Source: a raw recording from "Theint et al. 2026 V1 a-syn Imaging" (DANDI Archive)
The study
Lewy body dementias involve alpha-synuclein aggregates in cortical neurons and impaired visual perception. The authors inject primary visual cortex (V1) of Thy1-jRGECO1a mice with alpha-synuclein pre-formed fibrils, which seed such aggregates, or with a control solution, and image the awake mice through a cranial window over the following months.

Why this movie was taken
It is one of many recordings, of spontaneous activity or of responses to drifting gratings, made at several times after injection. Here mouse 123, awake and head-fixed, faces a black screen 5 months after injection; no visual stimulus is given. The file does not say which injection it got. Two-photon imaging, upper layers of V1. Left: fluorescence of the calcium indicator jRGECO1a, brighter when neurons and their processes fire; aggregates are not reported. Right: same field, rise above each pixel's 30th percentile in this clip, black 0% to white +60%; faint flickering grain is photon noise. Excerpt of 59.6 s from a longer recording, 0.4 s per frame (4 raw frames averaged), smoothed, pixels 1.1 µm. Frames are aligned sideways; motion in depth and bleaching are uncorrected. The clip was not chosen for its content and may be uneventful.

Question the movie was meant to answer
How much spontaneous activity is there in this field, where and when does it occur, and is it isolated or shared across the field?

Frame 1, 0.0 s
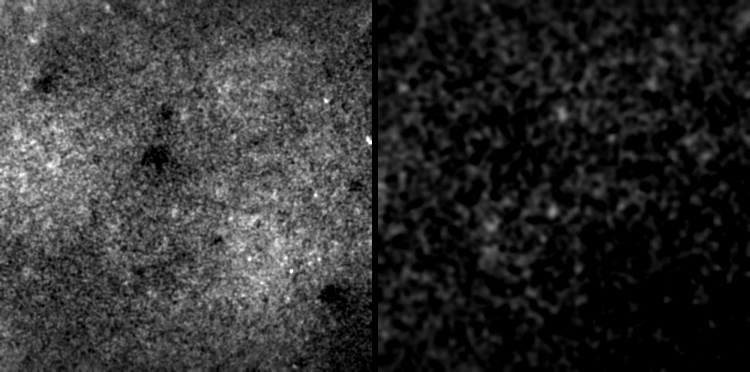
The pyramidal neurons of upper V1 are in a quiet moment here, with no shared burst under way. In Thy1 mice these excitatory cells carry jRGECO1a: each spike opens voltage-gated calcium channels, calcium binds the indicator, and fluorescence rises within tens of milliseconds. In V1 of Thy1-jRGECO1a lines it then halves in only about 0.11 to 0.18 s [PMC6181368], so a 0.4 s frame sums brief spiking and little carries over to the next. Dendrites, axons and boutons also carry the indicator, and their mesh probably makes the diffuse haze, in which few cell bodies stand out. The dark gaps lack indicator and are probably blood vessels or their shadows. The tiny fixed bright points are probably jRGECO1a accumulated in lysosomes, which responds poorly to calcium [PMC4846379], though boutons or lipofuscin are possible.

With only a black screen, firing must come from recurrent cortical circuits, thalamic input and arousal signals. The experiment asks whether seeded alpha-synuclein aggregation alters this activity, but this mouse's injection is unknown and aggregates are invisible here, so the clip alone cannot show an effect.

Now most of the tissue sits near its own baseline. A few compact spots, separated by quiet neuropil, rise modestly above the grain; they may be single cells or processes with raised calcium, but one frame cannot exclude noise. The next frames must show whether they persist, decay or recruit neighbours.

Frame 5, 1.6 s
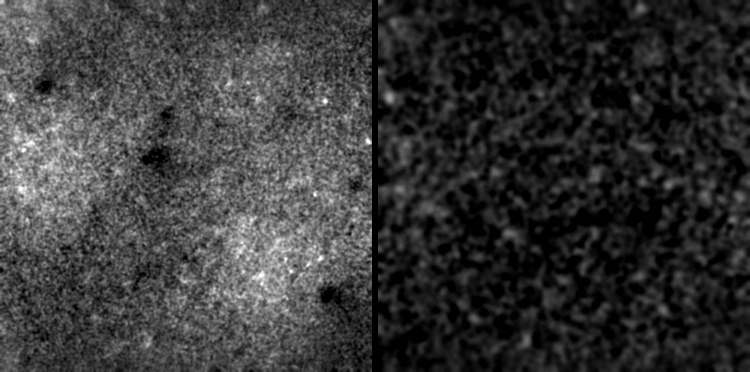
A brief, shared episode of activity has passed through this network, firing some neurons strongly while the surrounding neuropil rises weakly. Calcium climbs first in a small cluster and the nearby neuropil on one side of the field (0.4 s). By 0.8 s the rise is field-wide, about 14% above baseline, and several compact, roughly soma-sized sources light up, including distant ones. One cluster member stays bright from 0.4 to 0.8 s; a neighbour and a cell at the opposite edge remain strong at 1.2 s, when one further source appears far from both. By 1.6 s almost all have returned to baseline, with a remnant in the edge cell, as expected if spiking stopped and calcium was pumped out.

The diffuse rise is probably the summed activity of many axons and dendrites, perhaps driven by recurrent input or an arousal change. It begins on one side before it is shared, and the compact sources start and decay separately, which suggests real firing rather than the tissue moving through focus. The faint spots at 0.0 s did not persist, so they were probably noise.

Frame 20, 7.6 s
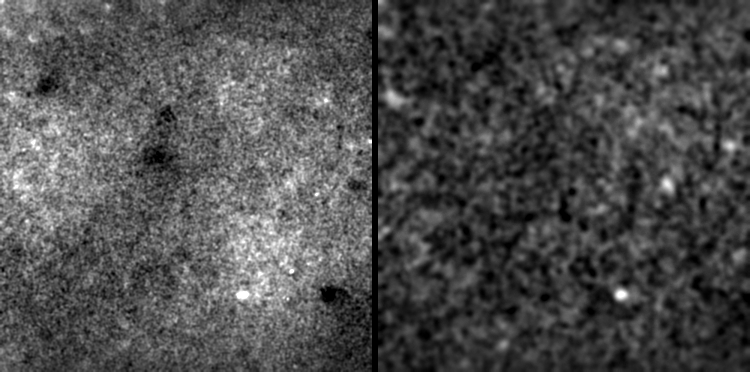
The network has moved from a shared burst to mostly sparse firing, with different pyramidal cells taking turns. At 2.4 s three cells spread over about 130 µm fire together while most neuropil stays dim. One cell flares strongly at 4.8 s, after a weaker rise at 4.4 s, with a second weaker source. At 6.4 s the edge cell that outlasted the opening burst fires again; it is still raised at 6.8 s and weakly so at 7.6 s. At 7.6 s the brightest is another cell close to one of the 2.4 s group, beside a few weaker sources, one of which had fired in the opening burst, and a raised neuropil. Some active sources are soma-sized with dim centres, as expected for an indicator largely excluded from the nucleus.

Cell bodies and neuropil are partly uncoupled: neuropil brightens without strong somata at 3.2 and 4.0 s, and both are low at 5.6 s. Local recurrent input probably brings only a few cells to threshold, whereas neuropil sums many processes, including those of cells outside the plane. The vessel gaps keep their outline to within the photon noise through the 7.6 s rise, so it is probably neuropil calcium rather than a shift in depth.

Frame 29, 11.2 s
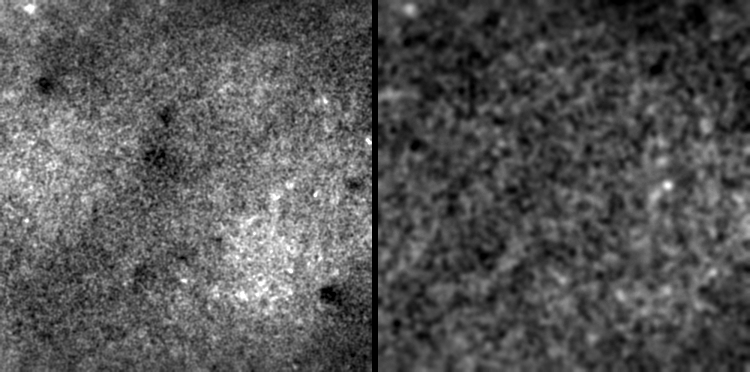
The network falls into a brief lull and then becomes active together again. The cell that was brightest at 7.6 s is still raised at 8.0 s but back to baseline by 8.8 s. Another cell at the field's margin fires at 8.0 s and fades over the next two frames. Neuropil calcium then drains across the field until, by 9.6 to 10.0 s, almost all of it sits at or below baseline. Fixed bright points and the tissue's fine structure persist through this low, so the drop probably reflects less spiking across many processes.

One cell near the earlier bright one fires alone at 10.0 s, in otherwise quiet tissue. At 10.4 s its signal fades and a source beside it rises, with the neuropil recovering most on that side. By 11.2 s the neuropil is raised field-wide, a source active at 7.6 s lights up again and a cell in a far corner fires. The largest vessel gap pales in that one frame, so a slight tissue shift cannot be excluded there, but the other gaps do not change with it.

The recovery therefore looks shared, while strong firing stays sparse. Fluctuating arousal or recurrent excitation could drive it; the lone cell firing first does not show that it triggered the rest.

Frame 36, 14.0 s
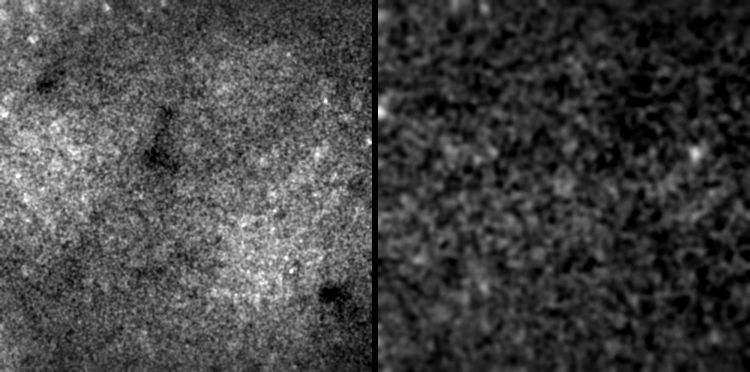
The network's firing stays sparse and keeps changing hands, while the shared neuropil signal rises and falls. Neuropil calcium drops from 11.2 s to a low at 12.0 s, where one pyramidal cell, which also fired at 2.4 s, flares far above its quiet surroundings, probably from a burst of spikes. It stays bright at 12.4 s as the neuropil recovers and has faded by 12.8 s. Strong firing therefore does not need a raised neuropil.

At 12.8 s several widely separated sources light up together with partly recovered neuropil. Most fade by 13.2 s, but a corner source remains raised through 13.6 s. Another cell on the opposite side rises at 13.6 s and outlasts the neuropil's decline at 14.0 s, as expected for an independent calcium transient.

The neuropil's swing down at 13.2 s and back up at 13.6 s is nearly field-wide. It is not too fast for calcium: jRGECO1a in these mice loses half its signal in under 0.2 s [PMC6181368]. The small vessel changes are near what photon noise gives, so synchronous rises and falls of activity in many processes probably explain most of it.

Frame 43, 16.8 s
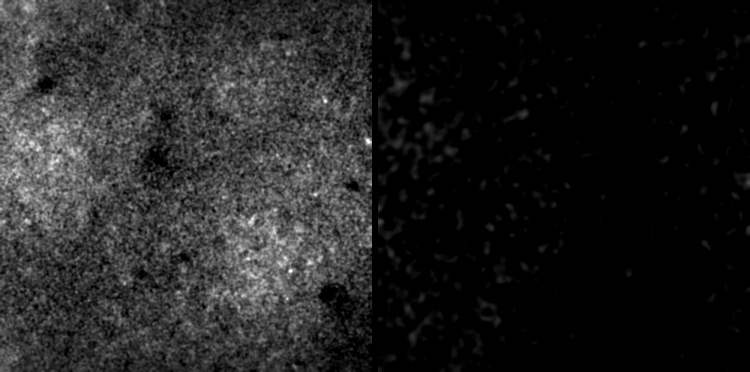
The pyramidal cells keep firing singly and briefly, then the whole field darkens abruptly. The cell that outlasted the neuropil at 14.0 s is back to baseline by 14.4 s, while the neuropil stays raised. At 14.8 s another cell flares alone near the field's margin, at the site that fired at 8.0 s. It is nearly gone at 15.2 s and rises again, weakly, at 16.4 s, when a distant cell flares. These short, unshared transients probably reflect brief spike bursts, repeated in the marginal cell.

By 16.8 s the flaring cell has faded and almost all neuropil lies at or below baseline, with slight residue mainly on one side. The drop takes one frame, which the indicator's fast decay allows. The vessel gaps and fixed bright points do not change beyond photon noise as the tissue dims, so a fall in shared input to many axons and dendrites probably explains the loss. It is a lull in common drive, and not proof that every cell is silent.

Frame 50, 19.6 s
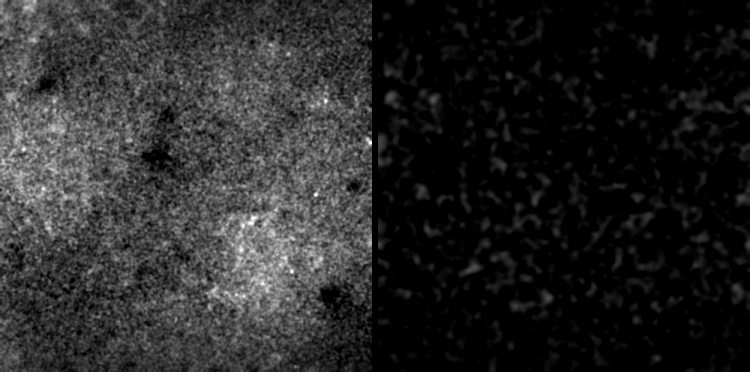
The neuropil brightens together twice and dims each time, while almost no pyramidal cell fires strongly. The first rise is nearly field-wide within one frame, by 17.2 s, and holds at 17.6 s with only small sources slightly above it, far weaker than the flares at 12.0 or 14.8 s. It collapses at 18.0 s, when one weak source remains at the field's edge, and returns at 18.4 s, most on one side and with no distinct source. It drops again by 18.8 s, and by 19.6 s most of the tissue is back near baseline, after a smaller rise with one or two faint sources at 19.2 s.

A shared input, perhaps linked to arousal, could raise calcium in many axons and dendrites without bringing the local somata to threshold. In V1, neuropil activity is known to be coherent over at least 200 µm and far more shared than the firing of nearby cells [PMC5519560], as seen here. The unequal rise on the two sides at 18.4 s, with vessel gaps unchanged beyond noise in most places, fits activity better than the tissue moving through focus.

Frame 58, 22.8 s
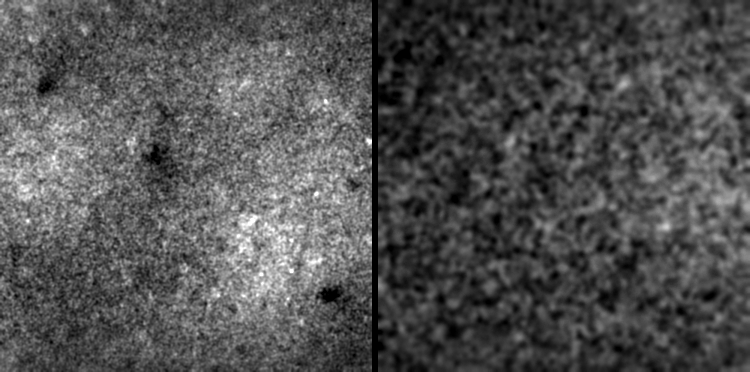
The pyramidal cells fire singly and briefly, the network then sinks into its deepest low so far, and the whole neuropil brightens at once. From a low at 20.0 s, the neuropil rises moderately at 20.4 s. At 20.8 s one compact source, about 10 µm wide and probably a soma, flares well above it, along with weaker ones on the opposite side. By 21.2 s it has faded, and another, some distance away, lights up clearly and is gone by 21.6 s. These separate, short-lived signals again suggest brief spike bursts.

At 22.0 s almost nothing in the field exceeds baseline: neuropil is about 12% below its usual level, so even the low signal between bursts probably contains ongoing activity. At 22.4 s one source at the field's edge fires while the neuropil is still low. The neuropil then rises field-wide within one frame at 22.8 s, most on one side and without any dominant soma. Shared synaptic input, perhaps arousal-linked, could do this. The upper central vessel gap pales slightly, but the fixed bright points and the other gaps hold, so most of the rise is probably calcium in axons and dendrites.

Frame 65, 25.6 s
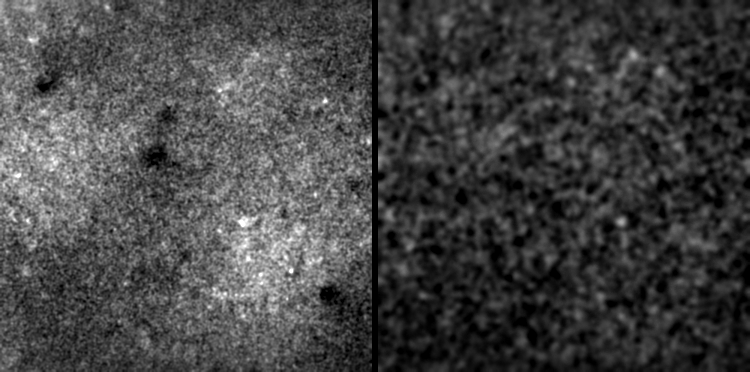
The neuropil loses its shared signal abruptly and recovers twice, while a few pyramidal cells still fire around those swings. The field-wide brightness lasts through 23.2 s, then collapses within one frame, most completely on the side that had been brightest. It partly returns at 24.0 to 24.4 s, at first mainly on the other side, is almost gone at 24.8 s and is moderately raised again by 25.2 s.

During the partial return at 24.0 s two compact sources about 35 µm apart flare, the stronger at the site that was brightest at 7.6 s; both have faded by 24.4 s, when a few others rise weakly, and all are quiet by 24.8 s. At 25.2 s a ring-like cell near a vessel gap fires and fades by 25.6 s; local calcium entry during brief spike bursts best explains these. The source standing out at 25.6 s lies on a structure bright throughout, so it is less certain.

Falls within one 0.4 s frame are expected for synchronous activity that stops, because jRGECO1a in these mice decays quickly [PMC6181368]. The unequal loss and recovery on the two sides also favours changing shared input over motion in depth.

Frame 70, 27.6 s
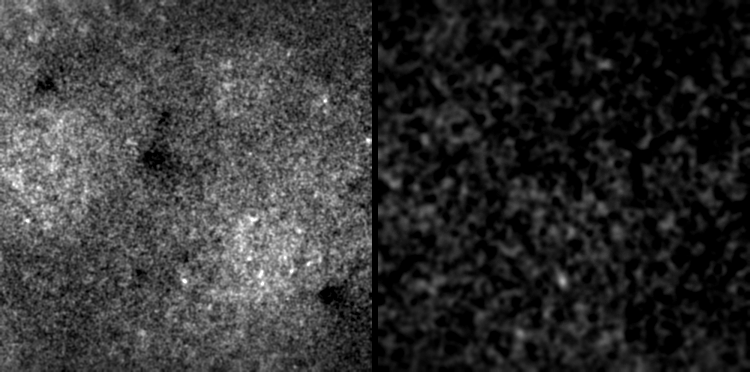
The network passes through another low, then its neuropil brightens together for a single frame, this time with several stronger local sources. The neuropil's signal drops at 26.0 s, is almost absent by 26.4 s and returns only weakly at 26.8 s. At 27.2 s it jumps field-wide, most on one side, where a few scattered sources stand above the haze. All are back near baseline at 27.6 s, when a different compact source rises alone against dim tissue.

That last source is probably a cell or process firing on its own, since the field around it is darkening. The strongest source at 27.2 s is harder to read: it sits beside a point bright throughout, so calcium entry or a better focus could explain it. The vessel shadows keep the same size in the bright and dim frames to within noise, so the shared swing itself is better explained by activity summed over many axons and dendrites. Unevenly placed sources at 27.2 s suggest that some cells joined it.

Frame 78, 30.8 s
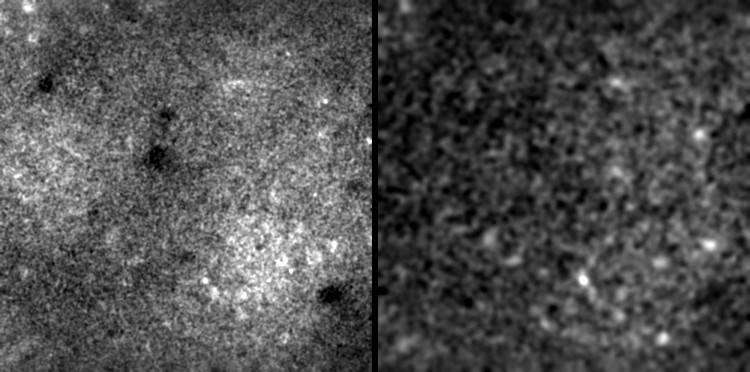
The network passes from a low, through isolated firing, to its most widely distributed co-activity since the opening burst. At 28.0 to 28.4 s neuropil calcium is low again. By 28.8 s two compact sources on the quieter side of the field flare, probably pyramidal cells or processes. One is gone at 29.2 s; the other weakens, brightens again at 29.6 s and is gone by 30.4 s. This outlasts most earlier flares and suggests repeated spike bursts, because it continues while the neuropil around it changes. Another source fires across the field at 29.6 s. At 30.0 s the neuropil rises, most on the quieter side, with several scattered sources, and partly falls at 30.4 s.

At 30.8 s neuropil brightens field-wide, now more on the other side, where several separated sources rise together. The strongest is close to, but distinct from, the 27.6 s source; it is narrower than most, with a faint trail that may be a neurite. Shared recurrent or arousal-linked input could recruit these cells. The change of side between 30.0 and 30.8 s and the uneven sources both support real, regionally weighted activity.

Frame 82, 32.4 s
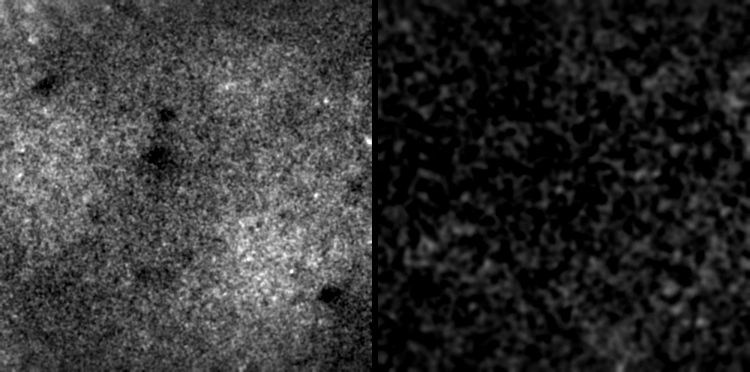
The network holds its shared activity for about 1.6 s, while strong firing passes from cell to cell, and then loses it within one frame. Neuropil calcium stays raised from 30.8 to 32.0 s. The strongest source of 30.8 s is much weaker by 31.2 s, when another close by and a cluster in a far corner light up. At 31.6 s two widely separated sources flare; the one nearer the field's margin remains raised at 32.0 s, as others appear. This staggered recruitment suggests that shared synaptic or arousal-linked drive brings different pyramidal cells to threshold at different times, and focus changes alone would not easily produce it.

By 32.4 s the neuropil is near baseline almost everywhere and every strong source is gone. Such a sharp ending is what this indicator should show when spiking stops together: its half-decay in V1 of Thy1-jRGECO1a lines is under 0.2 s, shorter than one frame here [PMC6181368]. The vessel gaps do not change beyond noise.

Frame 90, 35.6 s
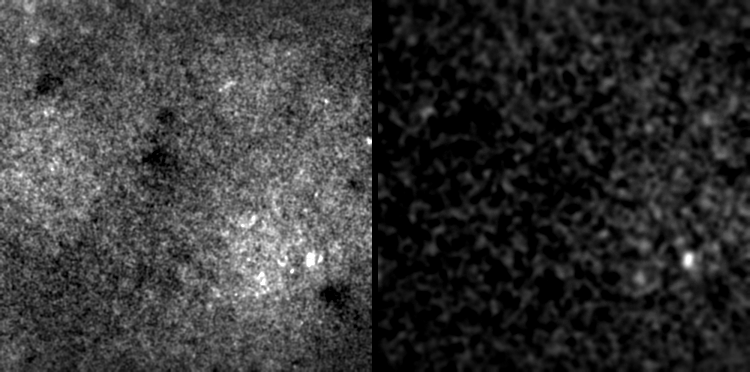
The network goes from a deep low to the strongest shared burst so far within two frames, and one pyramidal cell outlasts it. Neuropil calcium sinks further at 32.8 to 33.2 s, recovers modestly by 33.6 s as one corner source fires, then falls again at 34.0 s. Signal returns at 34.4 s mainly beside a vessel gap near the margin, where one compact source rises. At 34.8 s the neuropil jumps to about 26% above baseline across the whole field, roughly twice the opening burst, and a cell beside the central vessel gap flares strongly with several others.

By 35.2 s the neuropil has begun to fall but is still bright field-wide, and firing is redistributed: new sources flare far from one another while the cell beside the central gap weakens. The strongest lies about 25 µm from the 34.4 s source and is already raised at 34.8 s. Activity may thus have begun locally before spreading, though one such sequence does not show that it did. At 35.6 s the neuropil is mostly back down, but this cell stays bright, probably from continued spiking.

The vessel gaps stay dark through the peak, as they should if calcium rises in the tissue around them. Synchronous recurrent or arousal-linked drive to many processes is therefore the likeliest cause.

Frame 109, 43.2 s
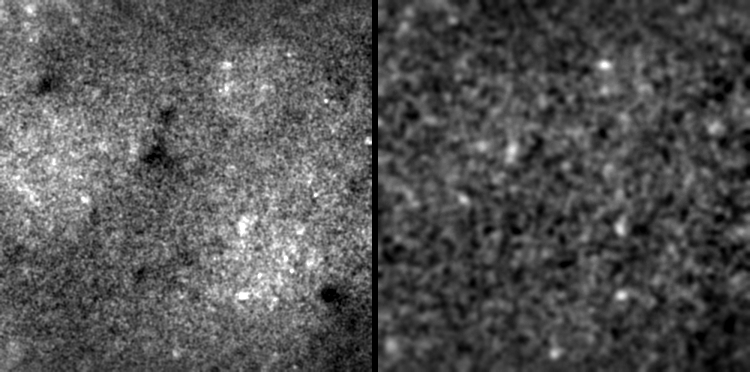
The network alternates between deep lulls and partial recoveries, then becomes active together again. The strong cell of 35.6 s fades over the next two frames and is quiet by 36.8 s, when a close neighbour flares amid raised neuropil on that side; the shift from one cell to the next suggests separate spike bursts. After a low at 37.6 s the neuropil rises field-wide at 38.4 s with a corner source. At 39.2 s only two sources at the field's edge stand out, and at 39.6 s almost everything is well below baseline except one small source. Moderate rises follow at 40.0 to 40.4 s, stronger on one side, and at 41.2 to 41.6 s, when a few separated sources fire; between and after them, at 40.8 and 42.0 s, the tissue is quiet.

The neuropil brightens at 42.8 s with several sources and is brighter still at 43.2 s, when half a dozen or more widely separated compact sources are raised, probably cells or processes recruited by shared recurrent or arousal-linked drive. One of them is the cell that fired repeatedly at 28.8 to 29.6 s. The vessel gaps show no matching change at 43.2 s, so the rise is probably real neuropil calcium. Sources on structures bright earlier are less certain than those on previously dim tissue.

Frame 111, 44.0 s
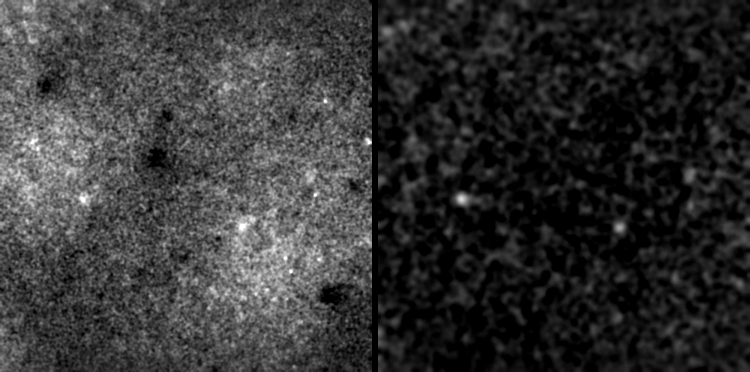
The shared burst gives way to firing in a few pyramidal cells, which reach their peaks or persist as the neuropil falls. Neuropil calcium drops partly by 43.6 s and is near baseline almost everywhere by 44.0 s. Most sources of 43.2 s, including the one beside the central vessel gap, are gone by 43.6 s. One source already raised then brightens further and is still the strongest at 44.0 s; it is the same cell that fired repeatedly at 28.8 to 29.6 s. A second, across the field, peaks at 43.6 s and falls back at 44.0 s; it had also fired at 41.2 s. A third stays bright from 43.2 to 43.6 s and then weakens.

These different time courses suggest that shared drive brought cells to threshold at different moments, with continued spiking prolonging some signals. The vessel gaps do not change beyond noise as the field dims, so the fall is probably the end of shared activity. Cells brightening against that fall are the clearest evidence of individual firing, although the third lies on a structure bright throughout and is less certain.

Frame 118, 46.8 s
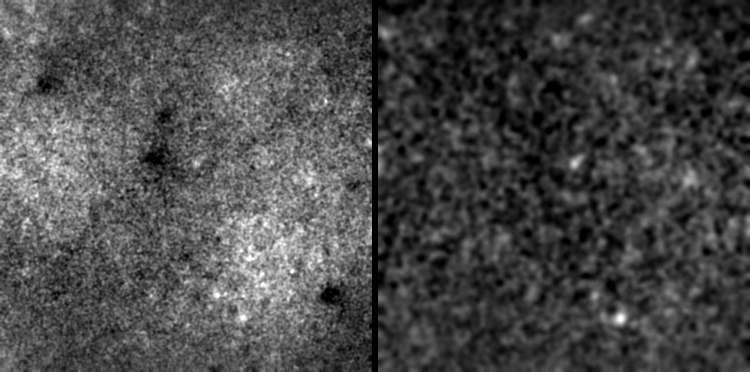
One pyramidal cell or process fires repeatedly while the shared signal around it comes and goes. The strong source of 44.0 s has faded by 44.4 s, when neuropil calcium rises mainly on one side, possibly from regionally clustered input. The repeating source is the one that peaked across the field at 43.6 s. Faint at 44.0 s, it brightens at 44.4 s and is weak at 44.8 s as a different cell near the margin flares, the one that fired at 36.8 s. It is moderately raised at 45.2 s, then peaks at 45.6 s in nearly quiet tissue, fades at 46.0 s and is lost at 46.4 s. Separate spike bursts explain this best.

At 46.4 s the whole field drops to a deep low, though fixed bright points and vessel outlines persist, so focus was not lost. By 46.8 s the neuropil is raised again field-wide. The repeating source is back weakly, and new ones flare beside the central vessel gap and far from it, suggesting some shared recruitment by common input.

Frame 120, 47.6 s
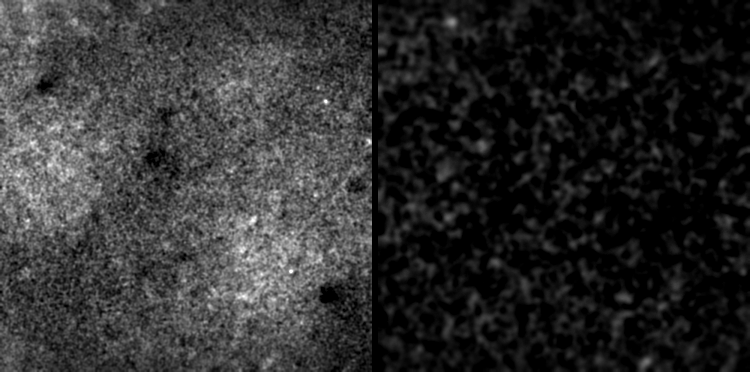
The network's brief co-activity ends, and calcium in its recruited cells and neuropil falls back over two frames. Neuropil signal has already dropped across most of the field by 47.2 s, while the strongest source of 46.8 s, far from the central vessel gap, is still visible but dimmer. It is gone by 47.6 s. This stepwise fade fits a short spike burst followed by calcium clearance, and the source lies on tissue that is not bright once it ends. The source beside the vessel gap is only a trace at 47.2 s and then lost.

By 47.6 s almost all neuropil is at or below baseline. A weak corner source, faint at 47.2 s, stands out slightly more, and another is barely raised at the opposite margin; either could be sparse firing. The vessel gaps are unchanged beyond noise as the field dims, so this low probably reflects less activity in many processes.

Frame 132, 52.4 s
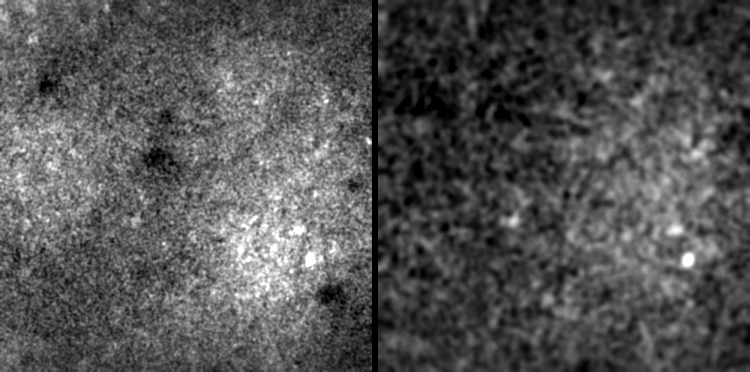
The network sinks into its deepest low so far, but four pyramidal cells fire within that decline before shared activity returns. The neuropil rises modestly at 48.4 s, with one compact source, the cell that fired repeatedly at 43.6 to 46.0 s. At 48.8 s the strong cell of 44.0 s fires again, and the neuropil falls through 49.2 and 50.0 s. At 50.8 s three widely separated sources flare in nearly silent tissue, one beside the central vessel gap. They fade at 51.2 s, when a fourth, at the field's margin, gives one of the strongest flares yet; this is the cell that fired at 8.0 and 14.8 s. The co-firing at 50.8 s without raised neuropil suggests a small co-active group or chance overlap, so strong firing can be shared without a field-wide burst.

At 51.6 s almost nothing exceeds baseline and the neuropil is about 14% below its usual level. Fixed bright points and vessel gaps persist, so this is probably a real pause in shared activity. By 52.4 s the neuropil is bright again, most on one side, and new sources rise. The strongest is the ring-like cell that outlasted the 34.8 s burst; it far exceeds the surrounding haze, so it is probably spiking. The cell that flared at 4.8 s also rises.

